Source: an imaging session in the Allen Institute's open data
# Strong gratings quiet most interneurons in upper visual cortex, and a few deep cells keep responding to fast drift

A strong visual stimulus might be expected to recruit inhibitory neurons in proportion to its strength. In this patch of mouse primary visual cortex, most did the opposite. Four in five became less active as a drifting grating gained contrast, and their highest sustained activity came in front of an empty grey screen. Fast gratings suppressed nearly nine in ten, while ten cells in the deepest planes responded vigorously.

The session holds a second surprise. After 43.5 minutes the whole population lost most of its visual response, although the cells stayed active and the mouse later went on stepping. The response came back clearly three times, for a minute or less, with its orientation code intact.

## The circuit and the experiment

Cortical inhibitory neurons inhibit one another as well as excitatory cells. Parvalbumin (PV) cells mainly target cell bodies, somatostatin (SST) cells target dendrites, and VIP cells and SST cells suppress each other. Other work shows that SST cells respond to high-contrast gratings, whereas VIP cells favour faint gratings and are suppressed by strong ones (Millman and colleagues, eLife, 2020). SST cells also respond well to large stimuli, which increasingly suppress a class called Sncg, while the Lamp5 class, common in layer 1, includes both excited and suppressed cells (Bugeon and colleagues, Nature, 2022).

Here a six-month-old female mouse expressed the calcium indicator jGCaMP8s in inhibitory neurons of all classes. Eight planes, 400 µm wide and 46 to 316 µm deep, were imaged about 9.5 times a second. They span roughly layer 1 to the bottom of layer 2/3 and held 528 cells, after discounting likely duplicates between planes. The cells' molecular classes are unknown, so any class assignment below is a guess.

The mouse had no task. It watched 1,095 gratings, presumably large, each shown for two seconds in one of eight directions, with a second of grey between them. One 14-minute block varied contrast from 5 to 80% at a drift rate of 1 Hz. The next varied drift rate from 1 to 15 Hz at 80% contrast. Six minutes of grey followed, and then both blocks were repeated. The mouse stepped in short bouts, moving the wheel 36% of the time but exceeding 5 cm/s only 2% of the time.

The stimulus log ran 20 seconds early and was realigned. The contrast, rate and direction of each trial were inferred from numbered conditions, in agreement with the cells' responses. Activity is given as percent fluorescence above baseline (ΔF/F), and responses as changes in percentage points from just before the grating. The first six findings concern the 725 trials before the visual response collapsed.

## 1. Contrast divides the interneurons six to one

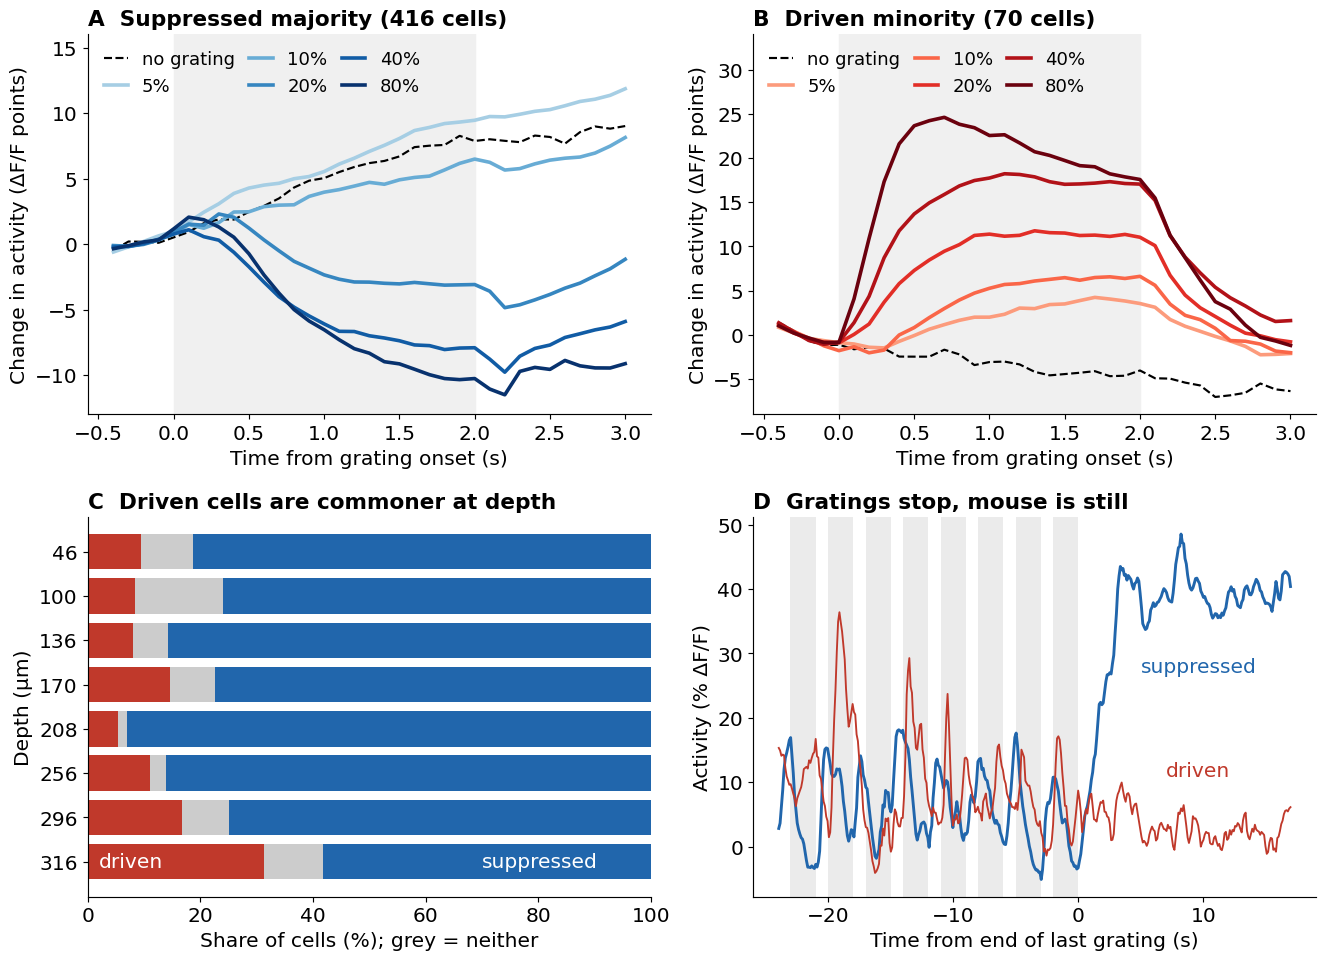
Activity fell with contrast in 416 cells (79%), the suppressed majority, and rose in 70 (13%), the driven minority. The two lie along a continuum, with the driven cells forming a long tail. At 80% contrast the minority gained 21 points and the majority lost 7 (panels A and B). The majority did climb by 7 points during 5% gratings, but it climbed by 6 when no grating appeared at all. Most of that apparent response is therefore recovery from earlier gratings. Suppression took over between 10 and 20% contrast.

The driven cells were quicker, reaching half their peak in about 0.2 seconds, against 0.8 seconds for the majority's decline. Some of that gap reflects the slow decay of calcium signals. Driven cells were also commoner at depth: 9% of cells down to 208 µm, but 31% at 316 µm (panel C).

The division was stable. Of 473 cells classified in the first contrast block, 465 kept their sign in the second, and no cell qualified when contrasts were shuffled. Among the suppressed cells, 97% showed the same trend when the mouse was still. Glow from surrounding fibres, the neuropil, affects the count but not the conclusion: 440 cells were suppressed with no correction for it, and 376 with its full subtraction. By a stricter definition, falling below their own pre-stimulus level at 80% contrast, 302 cells (57%) were suppressed, while about 110 (21%) rose above that level.

The driven cells behave like SST cells, and the majority like VIP or Sncg cells. Yet the majority is too large to be those classes alone, and Bugeon and colleagues found most classes predominantly excited by briefer, finer gratings. A plausible mechanism is that a large, sustained grating recruits SST cells, which inhibit other interneurons directly and also reduce the local excitation that feeds them. Fewer active interneurons need not mean less inhibition on excitatory cells, which were not recorded.

## 2. The majority is held down for seconds and rebounds on grey

When the gratings stopped for the long grey period, the majority rose from 7% to about 40% ΔF/F within three and a half seconds (panel D above). The rise involved 93% of its cells, and the wheel did not move. Activity then sagged slowly, to 24% in the sixth minute. This transition happened only once, but it shows that the one-second gaps between gratings were far from a resting state.

Single slow gratings left a long trace. Compared with a 5% grating, an 80% grating lowered the majority by about 17 points during its own trial. The deficit was still 13 points one trial later, 6 points after two trials and 3 points after three, some nine seconds on. By the fourth trial it had gone.

Fast gratings let go much sooner. Within the same block, the majority regained 15 points in the second after a 15 Hz grating, but only 4 points after a 1 Hz grating. The indicator can thus report a quick recovery, so the lingering suppression is at least partly neural, although slowly fading calcium probably lengthens its tail.

These cells appear to receive a steady background drive that visual patterns hold in check. One guess is that slow gratings add a lasting brake, such as GABA-B inhibition or adaptation of excitatory inputs, which fast gratings engage less.

## 3. Fast drift suppresses nearly everything except a small deep group

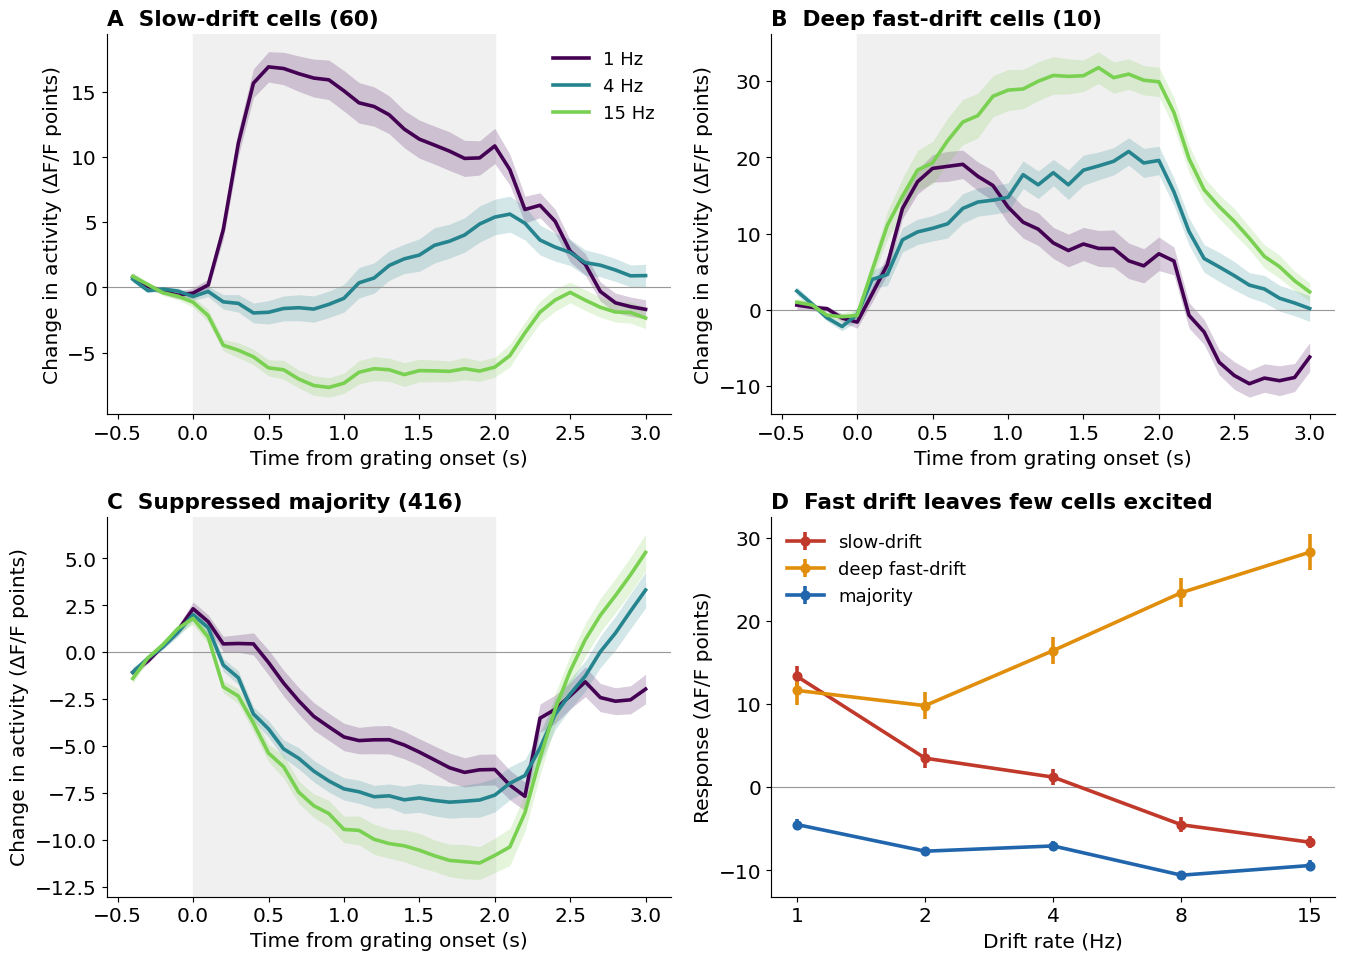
Gratings drifting at 8 or 15 Hz suppressed 466 cells (88%) and excited 23. Only 14 of those 23 also brightened without neuropil correction. Ten of the 14, including the nine strongest responders of all, lay at 256 to 316 µm. Their uncorrected fluorescence rose by about 8% while the neuropil around them dimmed. They make up 2% of the population and about 5% of the cells at those depths.

All ten belonged to the driven minority, which therefore has two parts. The other 60, the slow-drift cells, almost all responded best at 1 Hz. They gained 13 points at that rate and lost 7 at 15 Hz, and 48 of them were significantly suppressed by fast drift (panels A and D). The ten fast-drift cells gained 12 points at 1 Hz and 28 at 15 Hz. Their slow response peaked within a second and faded, whereas their fast response built for about a second and a half and held (panel B).

These cells were scattered across the field, a median 190 µm apart. They responded to fast drift in both halves of the block, and about equally whether the mouse moved (29 points) or sat still (27). Their 1 Hz response, however, was 21 points during movement and only 7 at rest, so their preference for speed was strong mainly in a still mouse. In the contrast blocks, where the mouse moved on twice as many trials, the same 1 Hz grating drove them by 30 points. Movement accounts for about a third of the difference between blocks. Adaptation to an unbroken run of strong gratings may explain the rest.

Their depth suggests cells with access to thalamic or layer 4 input, perhaps a PV or deep SST type. Whatever they are, the slow-drift cells cannot be the only source of suppression, because the majority was suppressed most when those cells were suppressed too. Fast gratings may act through the deep group, through cells below the imaged planes, or by withdrawing excitation.

## 4. Faint gratings favour the two camps along perpendicular axes

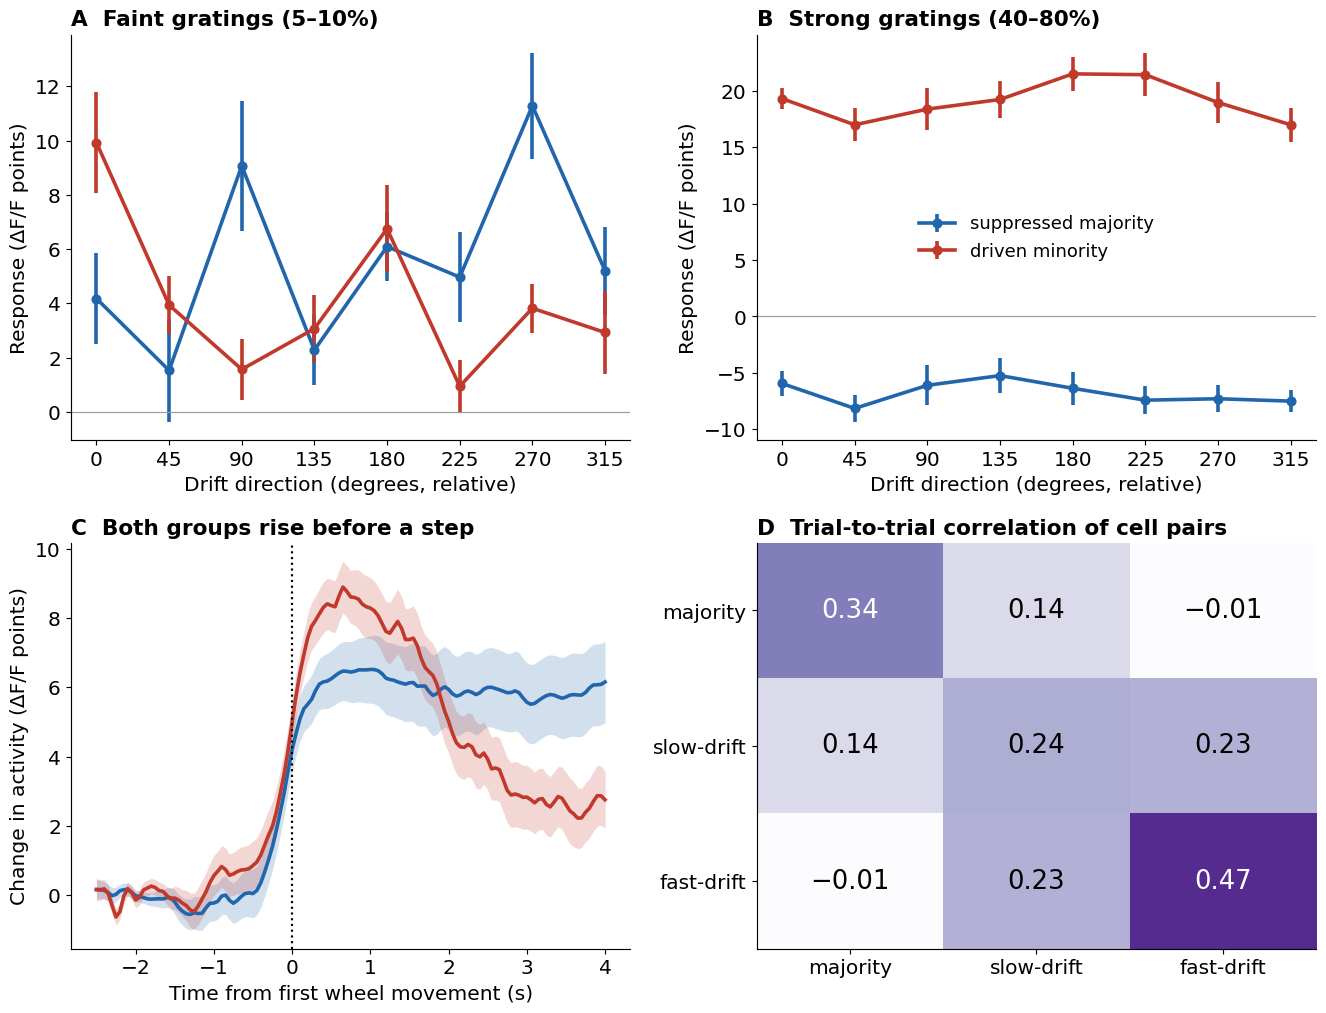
At 5 to 10% contrast, the balance between majority and minority depended on the axis of motion (panel A). Along one axis the majority rose by 10 points and the minority by 3. Along the perpendicular axis the majority rose by 5, no more than with a blank screen, and the minority by 8. The bias was shared by 325 of the 416 suppressed cells and 52 of the 70 driven cells. The shift in balance survived allowing for movement and far exceeded shuffled directions (p < 0.001, and 0.01 for the majority alone). It had the same sign in both contrast blocks, although the majority's bias was not significant in the shorter second sample alone.

At 40 to 80% contrast the group biases vanished (panel B), but individual cells still distinguished directions. Population activity identified the direction on 77% of held-out strong trials and 60% of faint ones, where chance is 12.5%. Most errors named the exact opposite direction.

Millman and colleagues found that VIP cells favour faint front-to-back motion. The bias here covered both directions along an axis, and its orientation on the screen could not be verified, so it may be a different effect. Mutual inhibition could magnify a small bias in weak input until strong input overwhelms it. That cannot be the whole account, since faint oblique gratings left both groups low.

## 5. Both camps rise just before the mouse steps

Vision pushed the two camps apart, but movement raised them together. Across 90 starts from rest, 397 cells increased their activity beyond what the stimulus predicted, and only four decreased it. About half of all cells still rose with full neuropil subtraction. The population rise was detectable about 0.2 seconds before the wheel moved and had reached 63% of its peak by then (panel C above). There was no clear sign of a longer ramp half a second or a second ahead.

The minority gained 8 points and fell back to 3 within four seconds. The majority gained 6 and stayed there. The early rise also appeared on the grey screen, reaching about half the size, so it does not require a grating. Movement enlarged the minority's response to strong gratings from 14 to 21 points, while barely changing the majority's suppression.

A shared arousal or motor-related input is the likely cause. Joint activation fits the finding that locomotion enhances both SST responses to large stimuli and VIP responses to small ones (Dipoppa and colleagues, Neuron, 2018). The lead is only about two imaging frames, and posture or whiskers may move before the wheel does, so it is weak evidence of motor planning.

## 6. The majority fluctuates as one broad sheet

Across repeats of the same grating, the activity levels of pairs of majority cells varied together with a mean correlation of 0.34, against zero for time-shifted activity. Distance hardly mattered: the correlation was 0.36 within 50 µm and 0.31 beyond 300 µm. Full neuropil subtraction left 0.22, and counting only the change from before each grating left 0.20. One common fluctuation carried 32% of the trial-to-trial variance of all cells, and wheel movement explained at most about 30% of the majority's joint variation.

The ten fast-drift cells formed the tightest group, at 0.47, yet were uncorrelated with the majority (panel D above), though that value ranged from −0.08 to 0.24 depending on how much neuropil was subtracted. They remained more alike than random deep cells even on the grey screen, which suggests shared input or mutual coupling. Slow-drift cells correlated with the majority at 0.14, which fell to 0.02 with full neuropil subtraction. Neither value suggests a simple seesaw, in which a strong trial for one camp would be a weak trial for the other.

Activity was mostly graded, with few cells dominated by rare large bursts. Only 25 had strongly skewed activity (skewness above 2, against a median of 0.7). Excitation by fast drift was nonetheless sparse. A single 15 Hz grating lifted about 5% of cells above measurement noise, while each fast-drift cell passed that mark on an average 73% of trials.

The probable arrangement is a widespread modulatory drive that sets the majority's level, with a smaller, separate source of input to the deep group. Pupil size was unavailable, so arousal without stepping could account for much of the shared variation.

## 7. The visual response switches off while the cells stay active

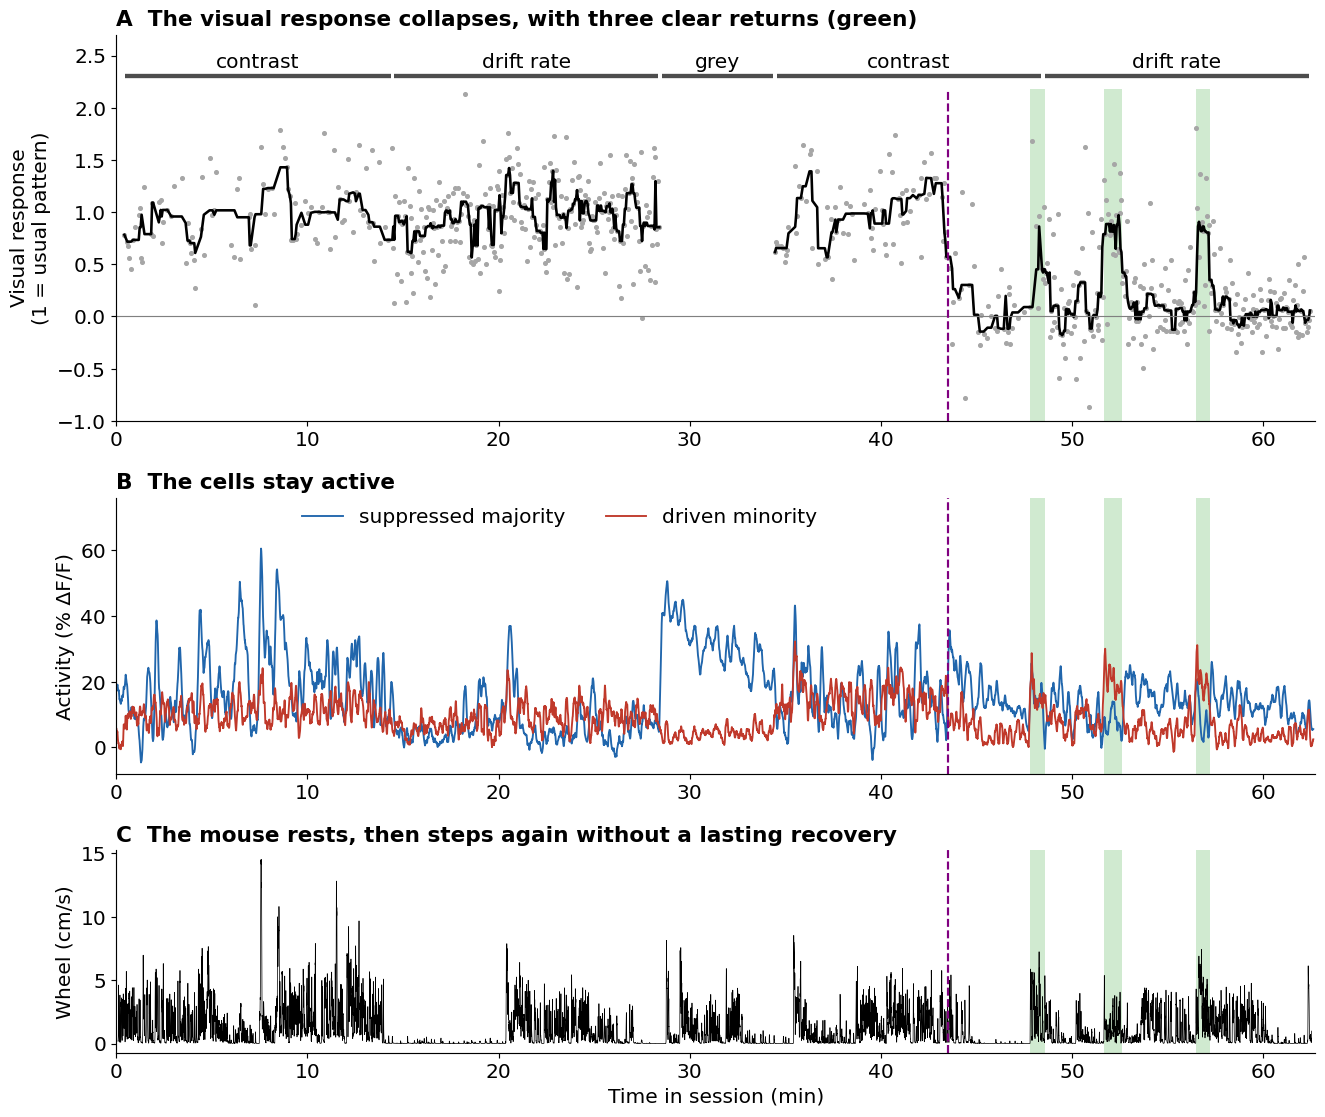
Each dot in panel A shows how strongly one high-contrast grating evoked the usual pattern of differences between cells, with 1 as typical and 0 as absent. At 43.5 minutes, partway through a block, this strength dropped from 1.11 in the preceding two minutes to 0.21 in the next two. It averaged 0.20 over the final 19 minutes. Fast gratings, which had suppressed 466 cells in the first drift-rate block, suppressed only a handful in the second.

Imaging failure does not explain this. Median cell brightness changed by under 2% across the transition, focus shifted by about a micrometre or less, and steps still raised the driven cells by 8 points. The mouse did slow down, and about a minute after the drop it sat still for three minutes (panel C). But stillness is not enough, for an earlier six-minute rest had left the response at 0.85. On trials with movement, at similar speeds, it was 1.08 before the transition and 0.37 after.

Three times, the response came back to about 0.8 for 45 to 60 seconds, each time with an abrupt bout of movement (green bands, picked by eye). During these returns, the tuning seen earlier in the session identified the orientation of strong gratings on 37 of 41 trials. The screen was evidently still working, the timing was still right, and the cells had kept their preferences. Between returns a weak signal remained, giving about 40% correct where chance is 25%. Other long spells of stepping failed to restore the response, which stayed near 0.2.

The best guess is that less of the image reached the retina, because the eyelid drooped or fluid covered the eye, and that vigorous movement briefly cleared it. That would remove excitation and suppression together, as observed. No eye video was available, and drowsiness or another central gate in thalamus or cortex cannot be excluded. A covered eye should also release the majority, as grey did. Its level in the last block did lie between those seen with strong gratings and with grey, but slow baseline drift leaves the extent of that release uncertain.

The returns were incomplete. On their 15 fast-grating trials, the deep cells responded fully, by 28 points. Yet the majority fell by less than half its usual amount, from a lower starting level, and the slow-drift cells rose instead of falling. Excitation thus seemed to recover better than suppression. A partly open eye, seeing a smaller stimulus, might cause this, but the trials are few.

## What the session suggests

In this one mouse, upper-layer interneurons showed three kinds of behaviour, with graded boundaries between them. A large, correlated majority was most active when there was little to see. A minority took over when slow patterns became strong, and a few deep cells kept responding when the patterns moved fast. Movement raised all of them, while the visual stimulus determined which was favoured. Whether these groups match molecular classes, and which of them inhibits which, would take cell identification and direct perturbation to establish.

